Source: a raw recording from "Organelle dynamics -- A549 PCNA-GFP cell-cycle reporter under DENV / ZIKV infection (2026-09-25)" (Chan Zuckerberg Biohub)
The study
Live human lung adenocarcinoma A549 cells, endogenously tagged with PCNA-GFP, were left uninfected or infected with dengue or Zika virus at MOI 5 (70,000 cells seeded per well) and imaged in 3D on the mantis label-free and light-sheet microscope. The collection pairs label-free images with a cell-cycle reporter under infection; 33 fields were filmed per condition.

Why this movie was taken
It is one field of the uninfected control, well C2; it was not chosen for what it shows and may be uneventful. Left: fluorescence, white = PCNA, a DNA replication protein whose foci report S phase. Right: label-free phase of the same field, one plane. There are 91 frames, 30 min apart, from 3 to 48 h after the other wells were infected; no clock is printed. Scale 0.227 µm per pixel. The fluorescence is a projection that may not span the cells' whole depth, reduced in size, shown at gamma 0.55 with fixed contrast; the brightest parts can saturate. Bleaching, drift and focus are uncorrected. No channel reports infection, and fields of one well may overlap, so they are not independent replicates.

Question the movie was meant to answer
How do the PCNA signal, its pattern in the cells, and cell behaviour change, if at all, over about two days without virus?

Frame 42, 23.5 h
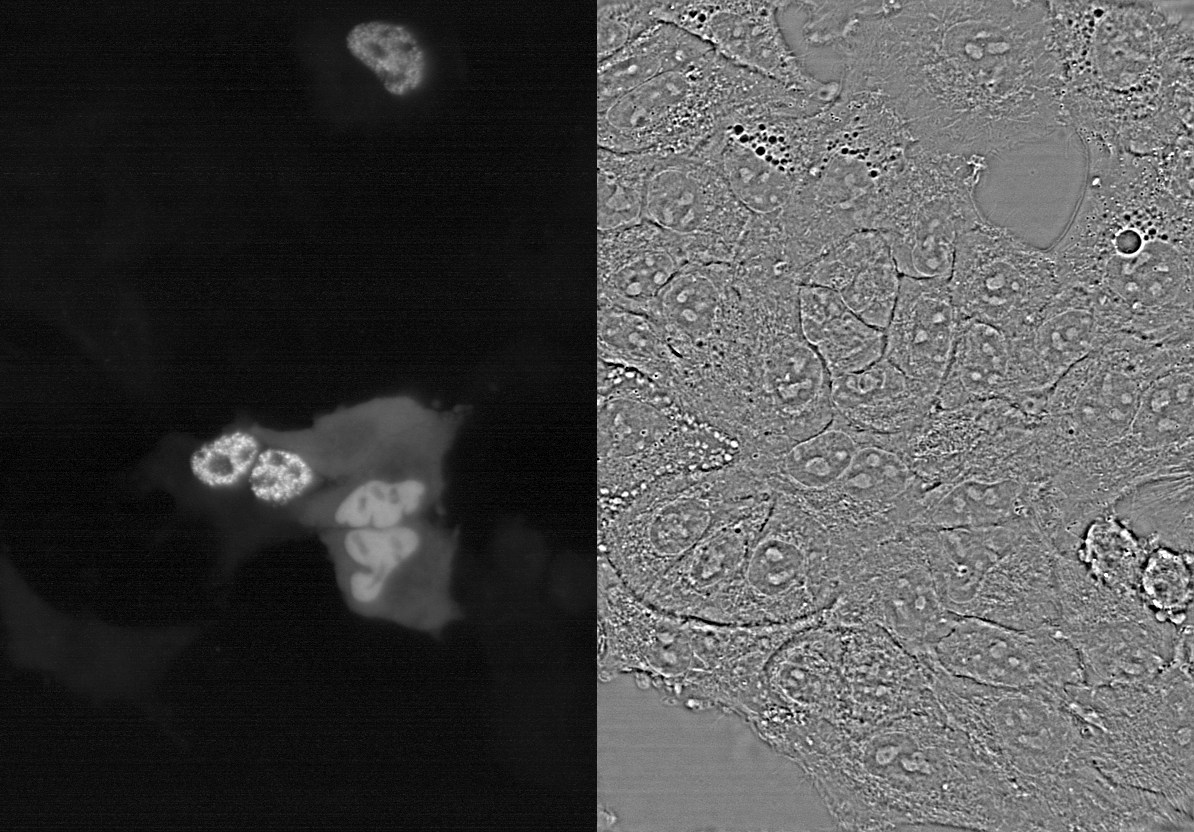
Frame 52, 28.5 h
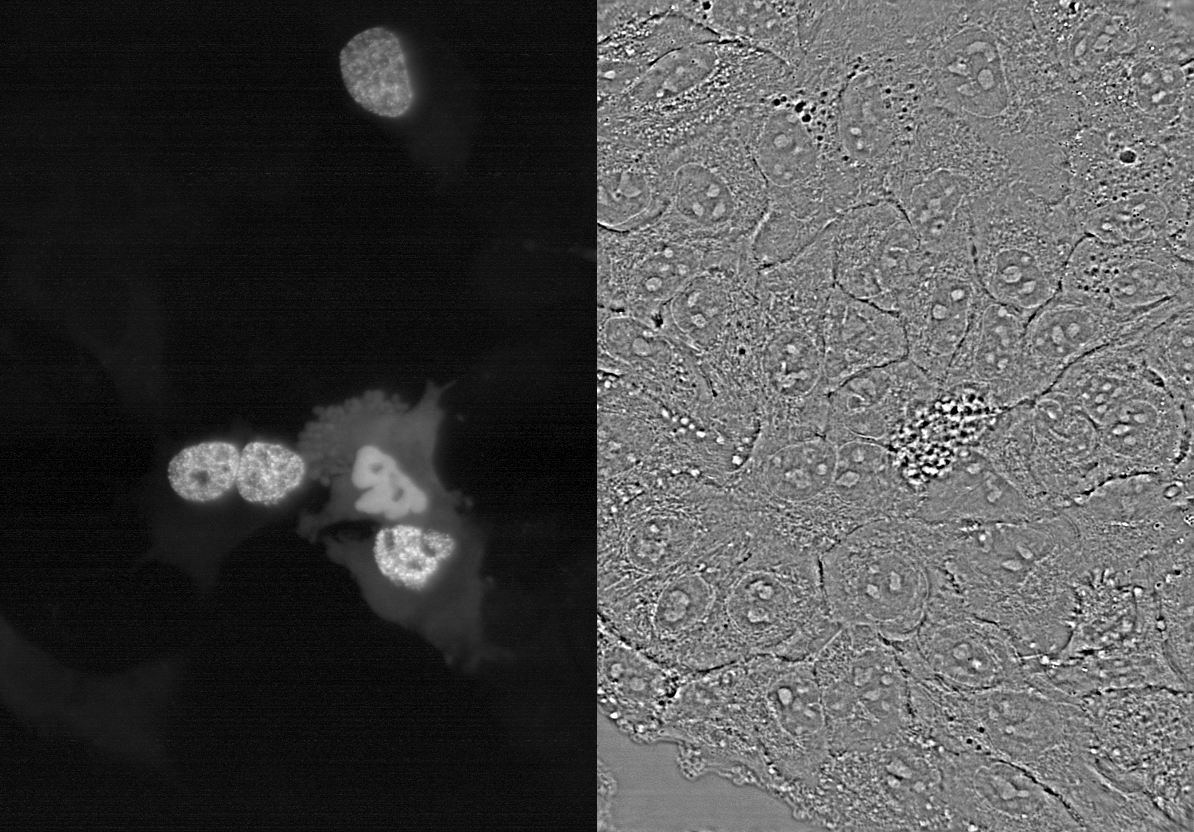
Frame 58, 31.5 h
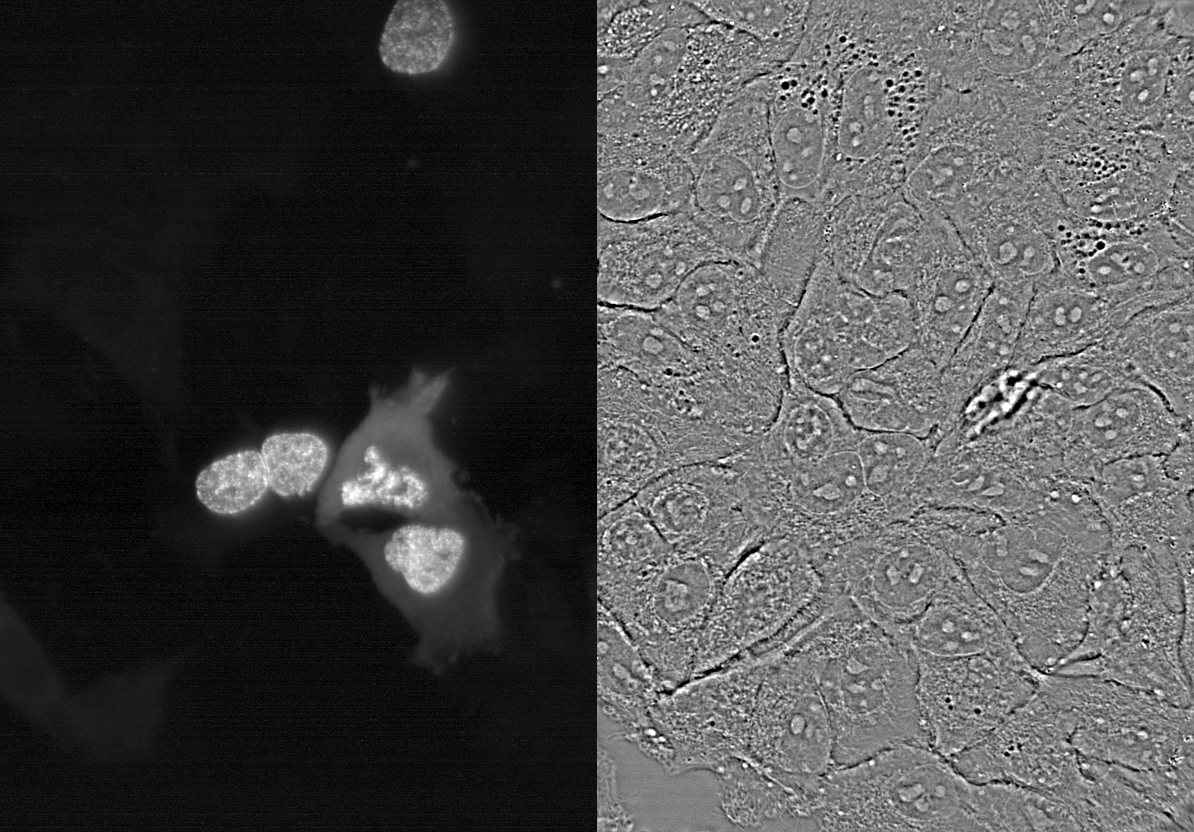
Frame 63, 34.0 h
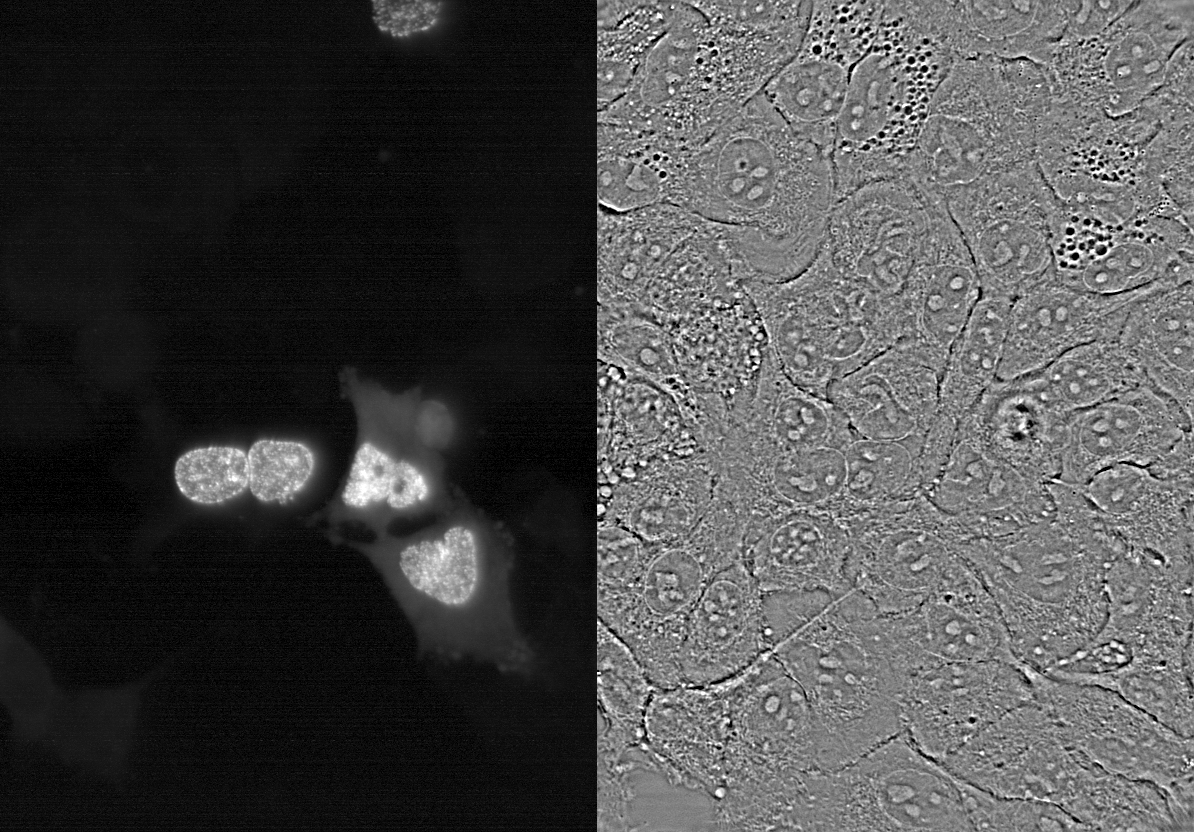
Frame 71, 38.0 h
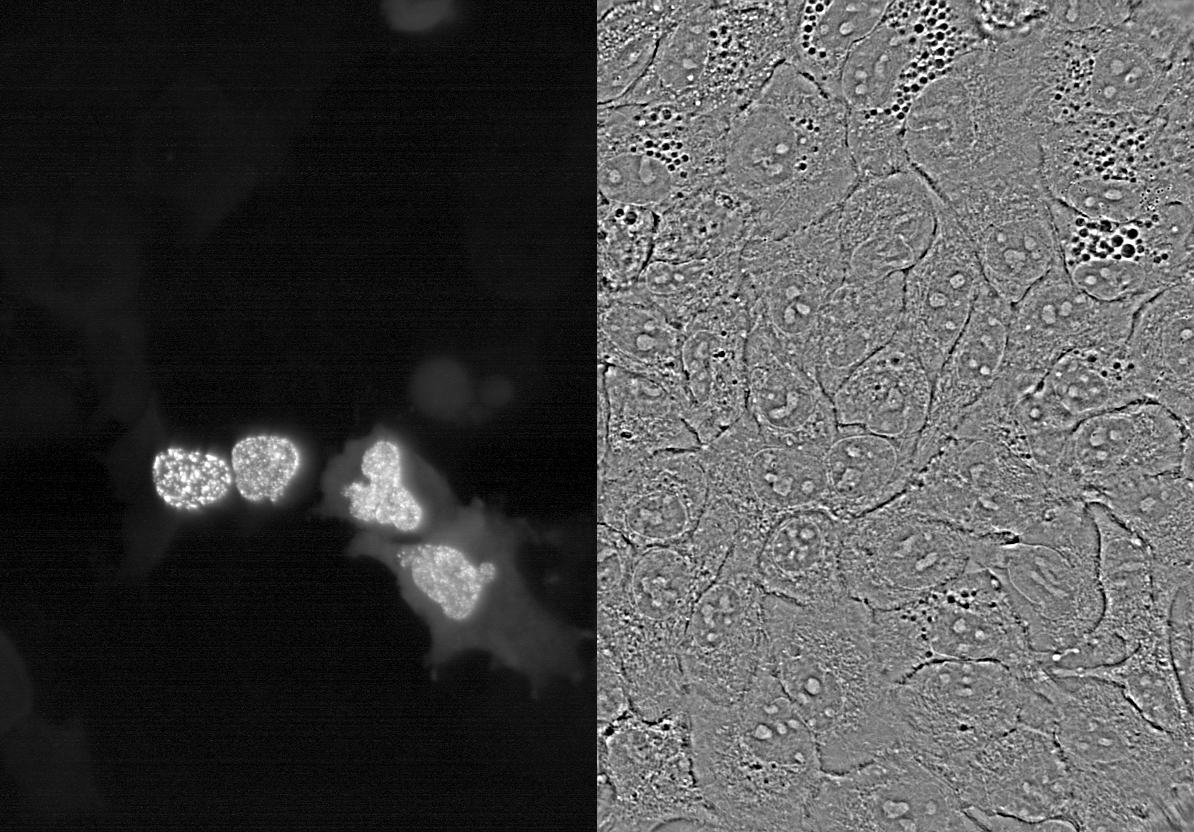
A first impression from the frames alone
Two nuclei in one cell start S phase together, finish about 5 h apart, then enter mitosis together. Seen: both nuclei are focal at 22 h, the left becomes diffuse by 39.5 h, the right stays focal to 43.5 h, and PCNA fills the whole cell by 44.5 h. Established: cell-fusion work showed that a G2 nucleus waits for an S-phase partner. Here it happens in an unperturbed live cell, with the wait readable nucleus by nucleus. Different finishing times despite shared cytoplasm suggest local, nucleus-intrinsic control of replication rate, perhaps from unequal DNA content.

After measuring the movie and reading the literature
Two nuclei, one cell: unequal replication, joint mitosis
In one uninfected lung cancer cell that appears to contain two similar-sized nuclei, both began copying DNA within the same half hour, one finished about 4.5 to 5 hours before the other, and the cell entered division within an hour of the slower one finishing.

In one cell (1 of 1; no second found in five other movies) the described timing is there. The wait itself could not be tested: there is no membrane, DNA or kinase marker.

A mononucleate A549 cell loses its nuclear PCNA at frame 17 and divides at 18, and its left product re-forms two nuclei by frame 20. The other product is a PCNA-bright body in which I see neither nuclear envelope nor nucleoli; it turns granular around 28.5 h. Phase is a single plane, so a nucleus could be missed, but the simplest inference is that both sister chromosome sets stayed on one side. The nuclei would then be nominally equal in DNA, which does not favour the first reader's unequal-DNA idea. Areas agree until frame 72 (3993 and 3921 px) and differ by 21% at 83.

Both nuclei become focal between frames 38 and 39. The right starts with stronger foci (0.286 against 0.188), falls behind from about frame 59 and finishes last. The left loses its foci between frames 72 and 73, the right between 81 and 83: a lag of 4.5-5 h. One frame later PCNA fills one body, which rounds and splits. Projection, bleaching or scaling cannot easily produce this, since both nuclei share every frame and the left keeps its mean signal.

Did the leading nucleus wait? It spent 5.5 h without foci. Nine closely viewed mononucleate cells took roughly 1.5-3.5 h, but at least four others took 3.5-8.5 h, so a chance long G2 is a serious rival. Neighbouring pairs divided separately in 4 of 4 cases, so proximity alone does not synchronise nuclei; one of these lacks a visible boundary, and calling it two cells is partly circular. Perinuclear PCNA was 1.27-1.89 times higher on the left in 7 of 7 frames from 74 to 82, then 1.09 at 83. I favour one cell, because of the single rounded mitotic body, without proof.

The record has no paper. The nearest paper opened, PMC6039720, shows PLK1 activity appearing as PCNA foci vanish; the two-nucleus rule is known from fusion work (from memory). PMC6721583 describes damage when a laggard is caught replicating; here its foci were gone first. What is left is a per-nucleus live record of a known kind of behaviour in one spontaneous binucleate cell. Why the speeds differed is unknown. The next test is many binucleate cells with membrane and DNA markers, asking whether mitosis tracks the last nucleus.

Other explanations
1. Coincidence, not a wait: the left nucleus simply had a long G2 that ended after the right finished. About 25%. For: at least four mononucleate cells have G2 of 3.5-8.5 h. Against: nothing decisive with one cell.
2. Two separate cells dividing together by chance. About 10%. For: perinuclear ratio left/right 1.27-1.89 at frames 74-82, overlapping 1.25-1.76 in a true two-cell pair in 0027. Against: no boundary seen in phase, 1.09 at frame 83, one rounded body at 85. Part of the right ring lies outside the cell, so the ratio is biased.
3. Separate daughters that re-fused before frame 83. About 5%. Not excluded without a membrane marker.
4. Unequal DNA content as cause of the lag: cannot tell. Against a gross difference: near-equal areas to frame 72. The left is 21% larger at 83, after longer without foci. Area is not DNA; a few missegregated chromosomes remain possible.
5. Stress from tetraploidy or imaging light: could lengthen S, but both nuclei share it, so it does not by itself explain the difference.
6. Projection: overlap of two cells at different depths could imitate one cell body; it cannot easily create the focal/diffuse difference.

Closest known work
Nearest opened: PMC6039720 (passages): human RPE cells with PCNA and a PLK1 sensor; mitotic kinase activity appears as PCNA foci vanish. Same principle; passages read concern single nuclei. Left as new: only a per-nucleus timing record in one spontaneous binucleate cell.
PMC8986533 (opened, passages): live PCNA imaging of newly tetraploid human cells, with S-phase damage and fewer foci. Passages read do not time two nuclei of one cell against each other.
PMC6721583 (opened, passages): asynchronous micronucleated and fused cells; chromatin still replicating shatters when the partner nucleus enters mitosis. Opposite outcome.
Nano 2019, Curr Biol, "Cell-cycle asynchrony generates DNA damage at mitotic entry in polyploid cells": seen only as a reference in PMC8986533, not opened; by title the nearest on asynchrony, and it may already contain this behaviour.
PMC5355243 (abstract only): live imaging of binucleate human cells through mitosis; abstract does not mention S-phase timing.
Heterokaryon fusion work (Rao and Johnson, from memory, not opened): G2 nuclei wait for S partners.

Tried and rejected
Two-cell reading tested with perinuclear rings: came out partly against the single-cell reading at frames 74-82 and for it at 83; not decisive, because the right ring extends outside the cell and the test failed in field 0168. Left/right was 0.66-0.90 at frames 60-68 and 1.00 at 72, so the gradient also reverses. Total intensity across mitosis was not used: debris merges with the cell and the projection may miss depth. Apparent binucleate pairs in 0070, 0027 and 0168 were set aside because each nucleus divided alone; for the 0070 upper pair this is circular. Threshold segmentation merged the nuclei; replaced by seeded watershed. My earlier statement that only one mononucleate cell had a long G2 was wrong; checks show at least four.

